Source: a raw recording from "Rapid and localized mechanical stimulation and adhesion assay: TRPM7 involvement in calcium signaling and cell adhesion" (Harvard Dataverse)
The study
The authors vibrate the gel beside human umbilical vein endothelial cells (HUVECs) with a glass probe and record intracellular calcium. One series varies the gel coating; the other compares siRNA against the ion channel TRPM7 with non-targeting siRNA.

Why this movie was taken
It is one of many single-field recordings in the siRNA series, not chosen for what it shows. The field was given TRPM7 siRNA 2 days earlier (from the file name), on fibronectin-coated 20 kPa polyacrylamide at 37 C. Left: DIC. Right: same field, YPet/ECFP ratio of the Cameleon sensor (higher = more calcium), log scale: blue <=1.5, cyan 2.0, green 2.7, yellow 3.7, red >=5. Brightness follows sensor fluorescence; colour in dim areas is unreliable. 40x widefield, no scale bar, about 0.4 µm per pixel (inferred). 25 unevenly spaced frames, 0-509 s: every 30 s to 120 s (frames 1-5), a pause, then 203 s (frame 6), every 4-10 s to 299 s (frame 18), then every 30 s. The stimulus (about 207 Hz, probe 6 µm from the cell edge per the paper) fell in the pause; it is not filmed and the probe position is not logged. Fluorescence is smoothed and background-subtracted, without bleach or drift correction.

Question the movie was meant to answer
Does the calcium ratio differ before and after the vibration in a TRPM7 siRNA-treated cell, and if so where, when and for how long?

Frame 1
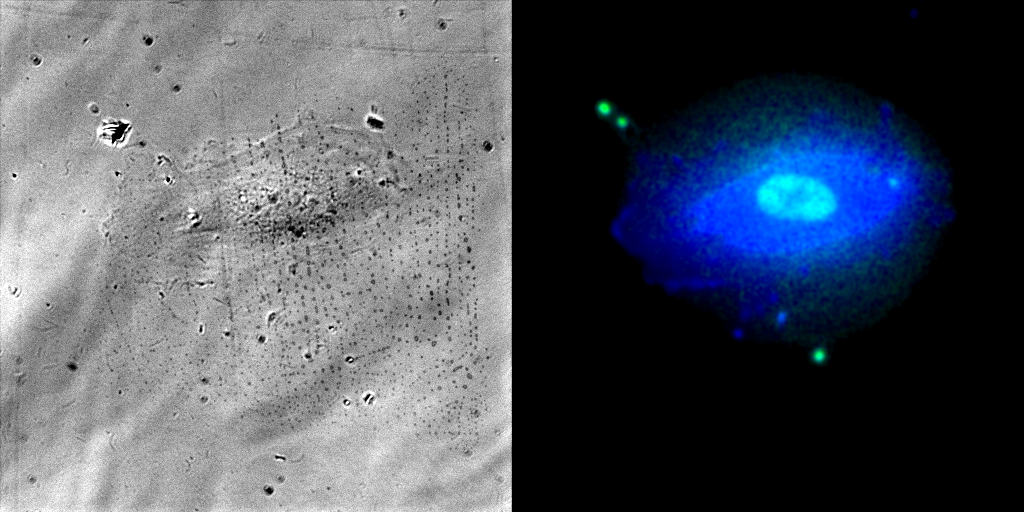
A single HUVEC lies spread on fibronectin-coated gel, its integrins presumably gripping the matrix and coupling it to the actin cytoskeleton. Resting endothelial cells hold cytosolic calcium near 100 nM by pumping it out of the cell and into the ER. Force on the adhesions or membrane can open cation channels, and the entering calcium may trigger further release from the ER. TRPM7, a calcium- and magnesium-permeable channel fused to a kinase, is one candidate for that entry. This cell received siRNA against it two days ago, though nothing here shows how much channel remains. The coming gel vibration asks whether calcium still rises.

The cell now appears to be at rest. Cameleon reports a low ratio through the cytoplasm, roughly 1.6-1.8, and the lamella at one end sits at or below 1.5, the bottom of the scale, with no local hotspot that stands out convincingly. DIC shows a granular, organelle-rich centre thinning into a flat margin. The nucleus reads higher, near 1.95, with a patchy middle nearer 1.85; sensor brightness is saturated there, so whether those patches are nucleoli cannot be told. The nuclear offset may reflect sensor behaviour or background rather than more calcium, so each compartment should be compared with its own baseline. The dim periphery and the isolated spots outside the cell are unreliable as calcium readings. One frame cannot establish that the baseline is steady.

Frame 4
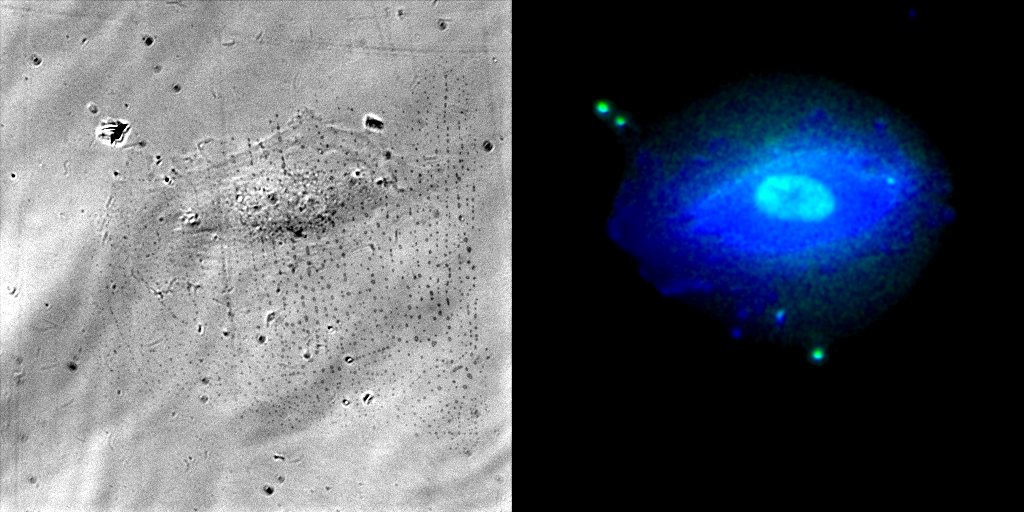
The unstimulated cell holds its calcium near baseline, with influx and leak presumably matched by plasma-membrane and ER pumps. Across these four pre-vibration frames (about 90 s by the stated recording schedule, rather than the labelled 64 s), Cameleon shows no wave or sustained rise: the nucleus stays near 2.0 and most of the cytoplasm near 1.5-1.8. This supports a quiet baseline, although a transient shorter than the 30 s gaps could be missed.

In the latest frame, the cytoplasm reads slightly higher along one long side of the nucleus and lower along the other. A local calcium gradient is possible, but the isolated spots outside the cell become two-toned at the same moment, so a small YPet/ECFP misalignment is more likely.

DIC shows the thin margin subtly changing its folds and fine processes while the cell stays spread, probably ordinary actin-driven remodelling. Neither observation tests TRPM7's role yet.

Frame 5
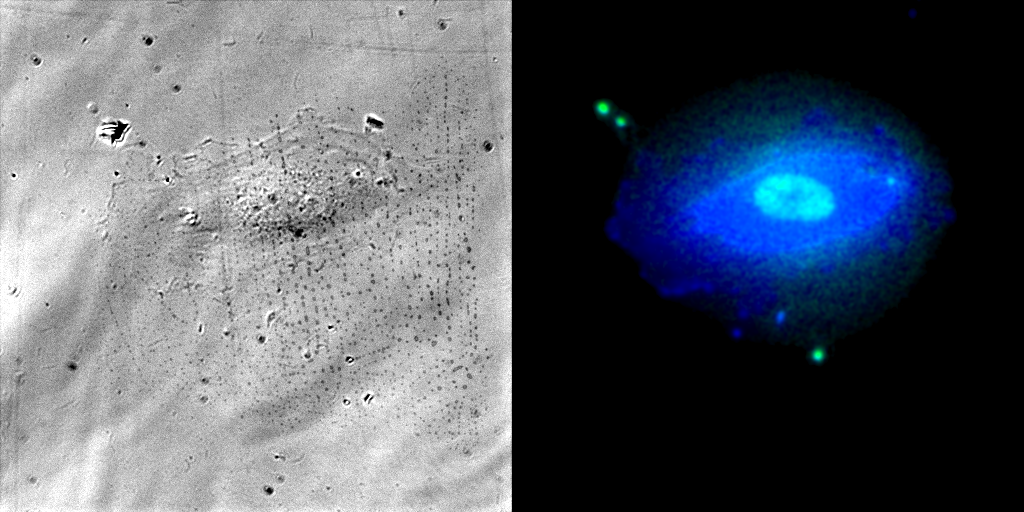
The cell reaches the end of its unstimulated period with calcium still held near baseline. This is the fifth frame, 120 s by the stated schedule and the last before the vibration. Cameleon still reads about 2.0 in the nucleus and 1.5-1.8 through most of the cytoplasm, with no wave or hotspot. The side-to-side difference around the nucleus has faded just as the spots outside the cell have become more uniform in ratio, strengthening the case for channel misalignment rather than a calcium gradient.

The thin margin is more active: DIC shows folds becoming more distinct along the edges beside the granular centre, while a branched fold farther inside the lamella partly fades. Actin polymerisation and myosin pulling probably drive this ruffling, although a small focus change could sharpen some edges. It occurs without a resolved calcium rise, so later margin movement alone would not be evidence of a response to vibration.

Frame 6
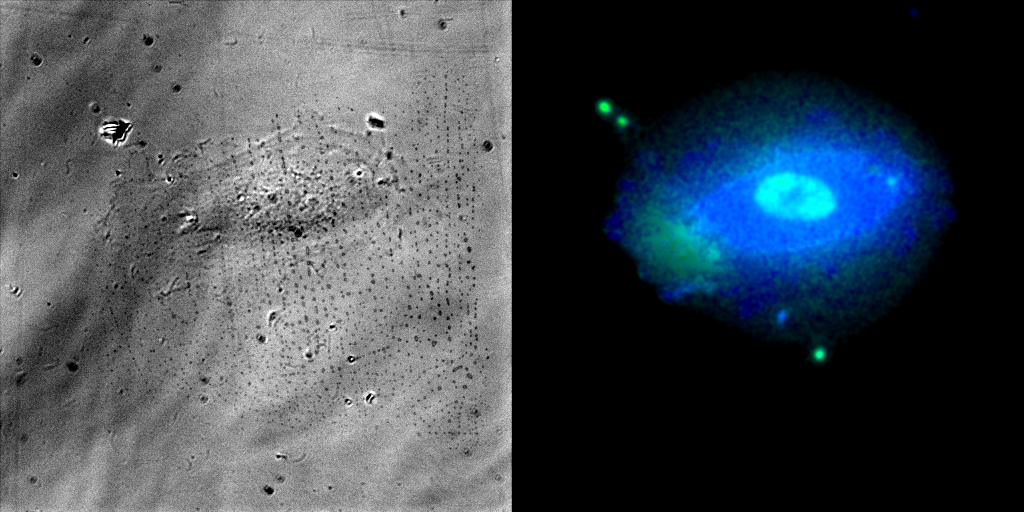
The cell now holds a local calcium rise at one end, while the rest stays near baseline. In this first frame after the vibration (203 s by the stated schedule), Cameleon reads about 2.0-2.1 in a diffuse patch of thin lamella beyond one tip of the bright central cytoplasm. The same area was at or below 1.5, the bottom of the scale, before, so the rise is at least 35-40%. The patch is strongest some 15 µm inside the margin, which reads only about 1.6-1.8. The nucleus remains near 2.0 and the perinuclear cytoplasm is little changed, so there is no cell-wide wave.

The surroundings were disturbed too: two small bodies lying beside the cell's flank near that end, one of them fluorescent and steady through all five earlier frames, have gone, so probe contact or fluid flow probably reached this side. DIC also shows short folds in the patch and beside the granular cluster at its inner edge, suggesting local deformation or contraction. Force there may have opened cation channels, or membrane strain may have let calcium leak in. Residual TRPM7, other channels and ER release all remain possible.

The patch is dim, so its value is uncertain. The rise's onset and any earlier peak fell in the unfilmed gap.

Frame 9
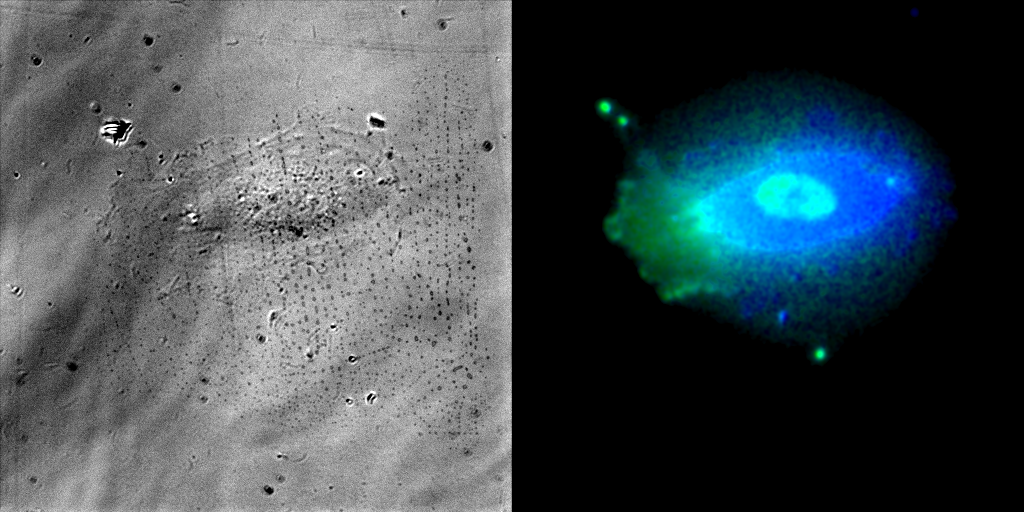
The calcium rise is growing and spreading from the end where it first appeared, so influx or release there is probably still outpacing pumping. Over these three frames (16 s, ending at 219 s by the stated schedule), Cameleon's raised patch climbs to about 2.3-2.4, fills the lamella at that end and reaches its scalloped edge at nearly the same level, then extends into the tip of the central cytoplasm, now near 2.0 from a baseline of 1.6. Most of the spread to the edge comes in the first two steps. The nucleus lifts only slightly, to about 2.0, while the far end stays near 1.65.

Filling the lamella and grading into brighter cytoplasm makes stray light less likely, and shows that pumps are not confining the rise. The inward front seems slower than typical regenerative ER waves, so local entry with buffered diffusion is plausible, though some ER release is not excluded.

DIC shows the short folds softening without clear edge retraction; slight defocus could contribute. TRPM7 siRNA did not prevent a rise here, but residual channel remains possible.

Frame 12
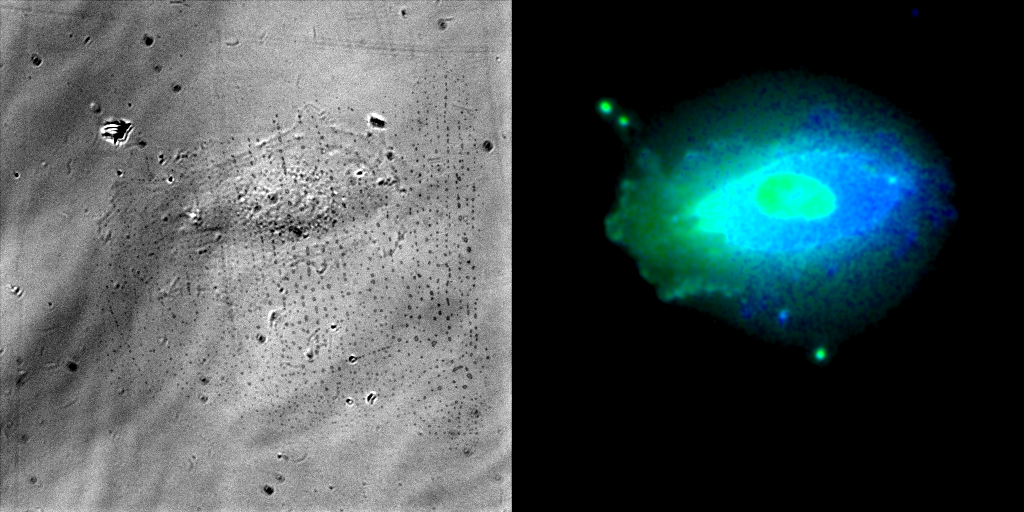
The calcium rise is moving inward and has now clearly reached the nucleus, so calcium is still spreading down its gradient from the affected end faster than pumps clear it. Over these three steps (20 s, ending at 239 s by the stated schedule), Cameleon climbs to about 2.0-2.1 in the central cytoplasm between that end and the nucleus. The nucleus rises from about 2.0 to 2.15, in step with the cytoplasm around it (both about 11-12% above baseline), as expected if calcium passes freely through the nuclear pores, as it does in neurons (PMC1950097). The far end rises from about 1.66 to 1.75, while the spots outside the cell hold steady, arguing against a ratio artefact.

The front advances roughly 1 µm/s. Its spread fits an effective diffusion coefficient of about 15-40 µm²/s, close to the 27 µm²/s estimated in wounded MCF7 cells (PMC7895973), so buffered diffusion from a local source can explain most of it. The cytoplasm beyond the nucleus, however, lifts by a few percent almost evenly along its length, slightly ahead of diffusion alone, so a weak cell-wide contribution, perhaps ER release, is possible. The first patch stays near 2.3 and no longer grows stronger, so entry there could be slowing.

DIC shows no clear contraction or edge retraction accompanying this spread.

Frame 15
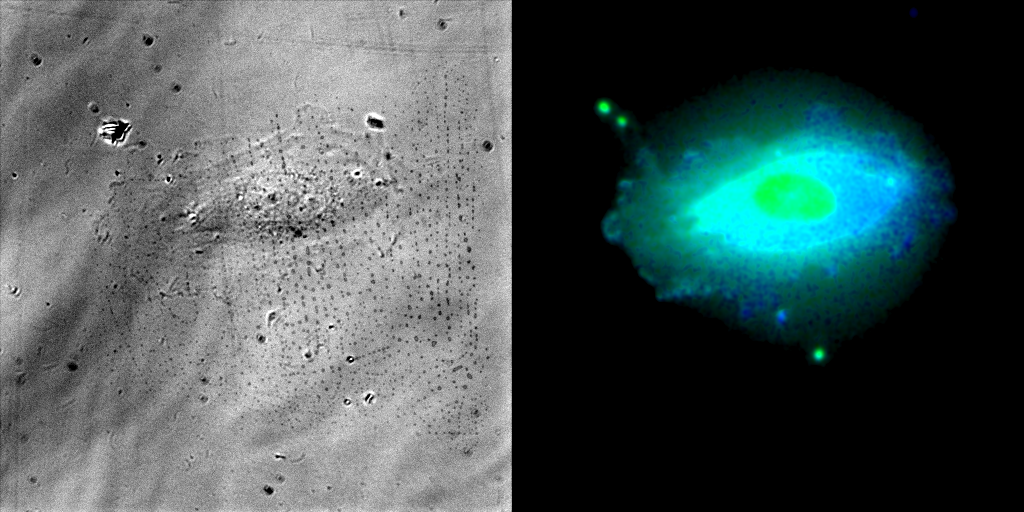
The cell is now clearing calcium at the end where the rise began while it still redistributes inward, so the local source has probably weakened or shut off. Over these three steps (30 s, ending at 269 s by the stated schedule), Cameleon falls in the original lamella from about 2.3 to 2.1, with the scalloped margin dropping furthest, to about 2.0. Meanwhile the nucleus climbs to about 2.3, and the cytoplasm beyond it rises to about 1.9. These opposite trends, with the outside spots steady, argue against bleaching or a global ratio shift and support the easing suspected earlier.

Channels may have closed or leaky membrane resealed. The thin lamella's large surface relative to volume should favour plasma-membrane pumping. The nucleus and the cytoplasm around it now both stand about 20% above their own baselines, so the nucleus is following its surroundings without a resolved lag. The gradual far-end rise is largely explained by buffered diffusion, though modest ER release is not excluded.

DIC shows slightly sharper marginal folds, possibly from focus, without clear retraction.

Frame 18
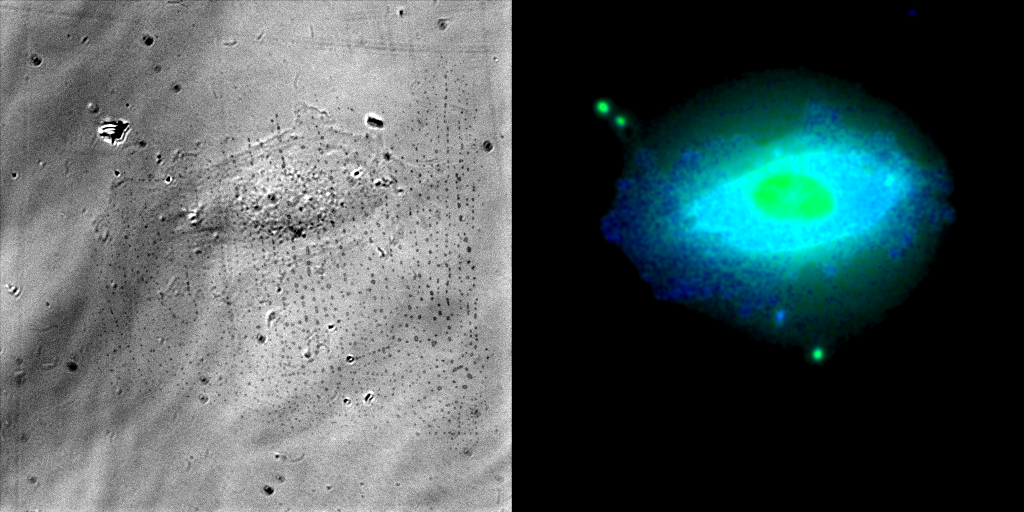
The cell is emptying the lamella where the rise began, while the last of the calcium evens out through its centre. Over these three steps, ending at 299 s by the stated schedule, Cameleon falls in that lamella from about 2.1 to 1.8, and at its margin from about 2.0 to 1.65. Most of the drop comes in the first two steps, then it slows, as expected if entry has stopped and pumps are catching up. The lamella is still above its pre-vibration level of 1.5 or less, so clearance is well advanced but not complete. The adjoining tip of the central cytoplasm eases to about 1.95 while the far end creeps up to about 1.9, nearly erasing the gradient between them. The nucleus levels off near 2.35 after a high point at 279 s, and the cytoplasm around it does the same near 2.0; both remain about 20% above baseline.

The local rise therefore stayed above half its peak until about 289 s, some 85 s of filmed time, plus any part hidden in the pause. The far end's slow approach to its neighbours still fits diffusion, without any sharp ER-driven jump.

DIC shows small folds fading in the recovering lamella while longer folds sharpen beside the granular centre, probably renewed actin ruffling like that before vibration.

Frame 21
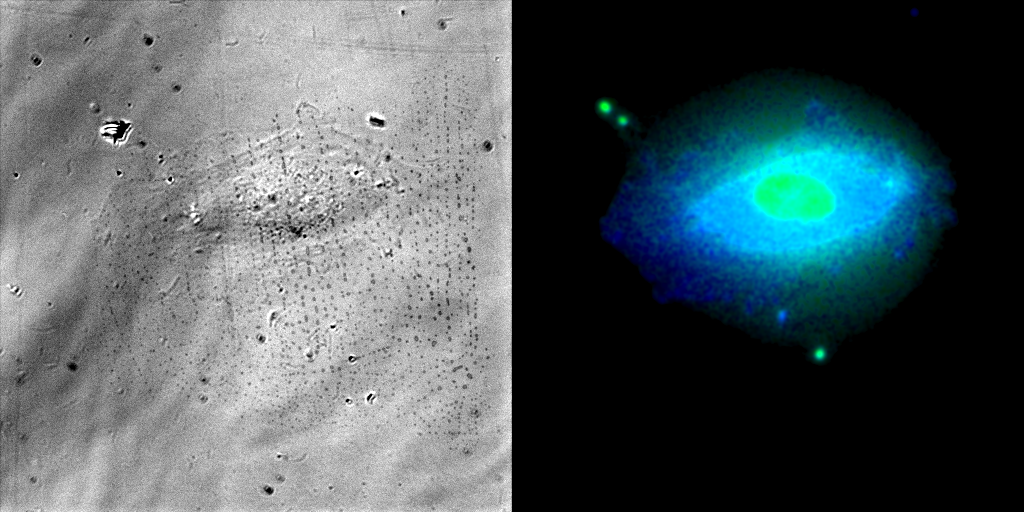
The cell is now clearing calcium throughout its cytoplasm, so pumping has overtaken redistribution even at the far end. Over these three steps (90 s, ending at 389 s by the stated schedule), Cameleon falls most at the central cytoplasm's tip nearest the original site, from about 1.95 to 1.8, and more gently around the nucleus, from about 2.0 to 1.95. The far end's slow climb has stopped and turned into a small fall, from about 1.9 to 1.86. The perinuclear cytoplasm is still some 15% above its resting level, so clearance is slow. Plasma-membrane and ER pumps probably share this work, but the ratio cannot separate them.

The nucleus declines alongside, from about 2.35 to 2.27, and is about 16% above its own baseline. Its ratio to the surrounding cytoplasm has stayed nearly constant (about 1.14-1.17) since before the vibration, so nuclear and cytoplasmic calcium appear to fall together, with no sign of calcium trapped in the nucleus. Its higher absolute reading is a standing offset.

DIC shows modest fold remodelling, with the cell still spread and no second rise.

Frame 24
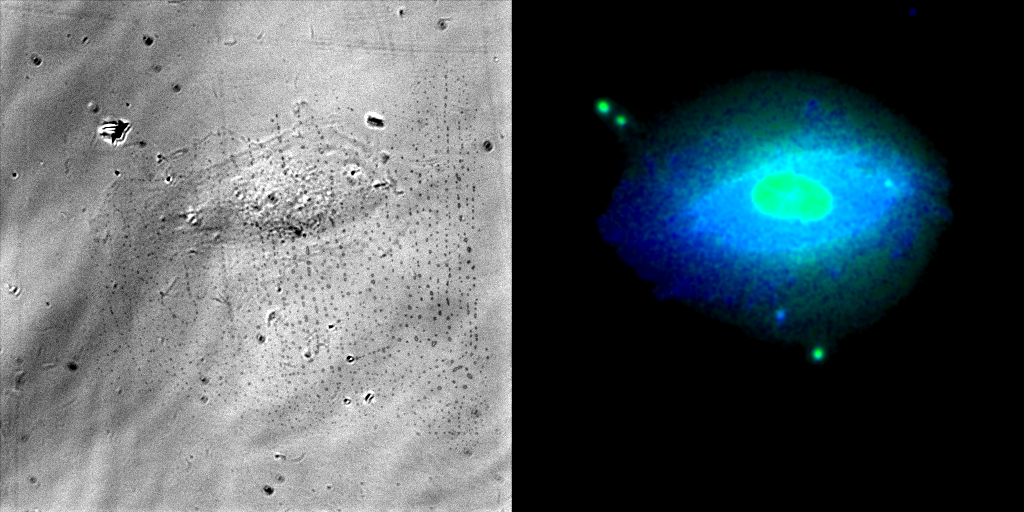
The cell continues to lower its calcium slowly, with cytoplasm and nucleus falling in parallel and neither yet at rest. Over these three steps (90 s, ending at 479 s by the stated schedule), Cameleon eases in the cytoplasm around the nucleus from about 1.94 to 1.89, against about 1.7 before vibration. The decline is far slower than in the lamella earlier, as expected when pump activity falls towards balance with the resting leak, though a small continuing leak is also possible. The original lamella is back near 1.5, with its margin at the bottom of the scale, and there is no second rise.

The nucleus slips from about 2.27 to 2.22, still above its baseline of 1.95. That is 12-14% over baseline, about the same as the cytoplasm around it, so the nucleus shows no separate retention. Bleaching could contribute, although the spots outside the cell hold steady.

The cytoplasm reads slightly higher along one long side of the nucleus, possibly channel misalignment again, since the outside spots are two-toned too. DIC shows fine folds shifting in the lamella of the still-spread cell, so actin remodelling probably continues without a resolved calcium rise.

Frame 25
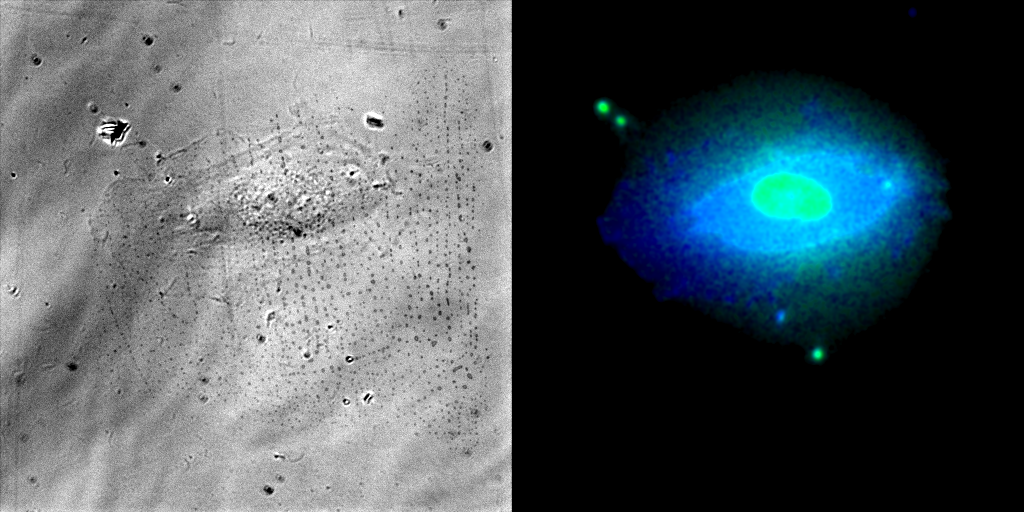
The cell ends the recording with calcium nearly level but still somewhat above rest through its centre, so pumping and leak are close to balance without having fully restored the baseline. Over this last 30 s step, Cameleon stays near 1.9 around the nucleus, against about 1.7 before vibration, while the original lamella remains near 1.5, with no second rise. The nucleus reads about 2.2 against its baseline of 1.95. Both compartments are thus about 12-13% raised, so recovery is incomplete in both alike; slow sensor drift could account for part of this.

DIC shows the thin margin and nearby folds more distinctly at the recovered end, from ruffling or a slight focus change; the cell stays spread.

Calcium therefore did rise after vibration: first at one end, then inward, falling from that lamella most steeply around 269-289 s and from the central cytoplasm only partly over the next few minutes. TRPM7 siRNA did not abolish the response, but one cell with unmeasured knockdown and no control here cannot show whether it was weakened or which channel carried it.

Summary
Endothelial cells keep cytosolic calcium low by pumping it out and into the ER, so force that opens channels or strains the membrane can produce a sharp local rise. From 0 to 120 s this TRPM7 siRNA-treated HUVEC was quiet: Cameleon read about 1.6-1.8 in the central cytoplasm, 1.95 in the nucleus and 1.5 or less in the lamella at one end. At 203 s, after the unfilmed vibration, that lamella read about 2.0-2.1. It climbed to about 2.35 by 219-223 s while the rise moved inward at roughly 1 µm/s, lifting the central cytoplasm and the nucleus by about 20%. Buffered diffusion from a local source explains most of this, with an effective coefficient of 15-40 µm²/s (27 in wounded MCF7 cells, PMC7895973). The far half rose slightly faster than diffusion alone, so weak ER release or other cell-wide entry is possible.

The source lamella had fallen to about 1.6-1.8 by 299 s, as the far end was still rising, and reached its floor at about 420-450 s. The central cytoplasm declined slowly and ended near 1.9, and the nucleus near 2.2. Both remained about 12-13% above baseline.

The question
Partly answered. The ratio clearly differs before and after vibration. Frames 1-5 (0-120 s) show no rise; frame 6 (203 s) shows about 2.0-2.1 at one end; frames 7-18 show its growth, spread and partial local recovery by 299 s; frames 19-25 (to 509 s) show slow, incomplete decline in cytoplasm and nucleus together. The local rise stayed above half its peak for about 85 s of filmed time. Its onset fell between 120 and 203 s, and an earlier peak could be hidden there.

The timing and the one-sided start suggest vibration caused it, and three other TRPM7 siRNA cells from the same day also show a local edge rise in their first frame after stimulation. There is no sham stimulus, however; a non-targeting control cell rose cell-wide by about 18% with no stimulus, and the probe position is unknown. Without matched controls or a knockdown measurement, TRPM7's role cannot be assigned.

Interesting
1. Nucleus and surrounding cytoplasm rose and fell together, at a nearly constant ratio (about 1.14-1.18), and both stayed raised at the end. Calcium probably exchanges freely through nuclear pores, as reported in neurons (PMC1950097), although widefield light from cytoplasm above and below the nucleus would also couple them. Slow recovery could mean a persistent leak; drift is possible, since another TRPM7 siRNA cell drifted up about 2% before its stimulus. Test with confocal imaging, a nuclear-targeted sensor and a calcium-insensitive one.

2. The inward front was slow and mostly non-regenerative, so ER amplification was probably weak. I am moderately sure; the scale is inferred and Cameleon itself buffers calcium. Test with calcium-free bath, thapsigargin and faster imaging.

3. The rise was first strongest about 15 µm inside the lamella, reached the scalloped margin within 10 s, and cleared fastest at that margin. Small bodies beside that flank vanished during the pause, so the disturbance probably reached this side. Entry may have centred on inner adhesions or a membrane wound; laser wounds in MCF7 cells close in about 5-7 s (PMC7895973), so a rise still growing 16 s into the filming would need a slower-sealing one. My confidence is low, because the area is dim and onset was missed. Image adhesions and a membrane-impermeant dye through the stimulus, with probe position recorded, then inhibit plasma-membrane pumps.

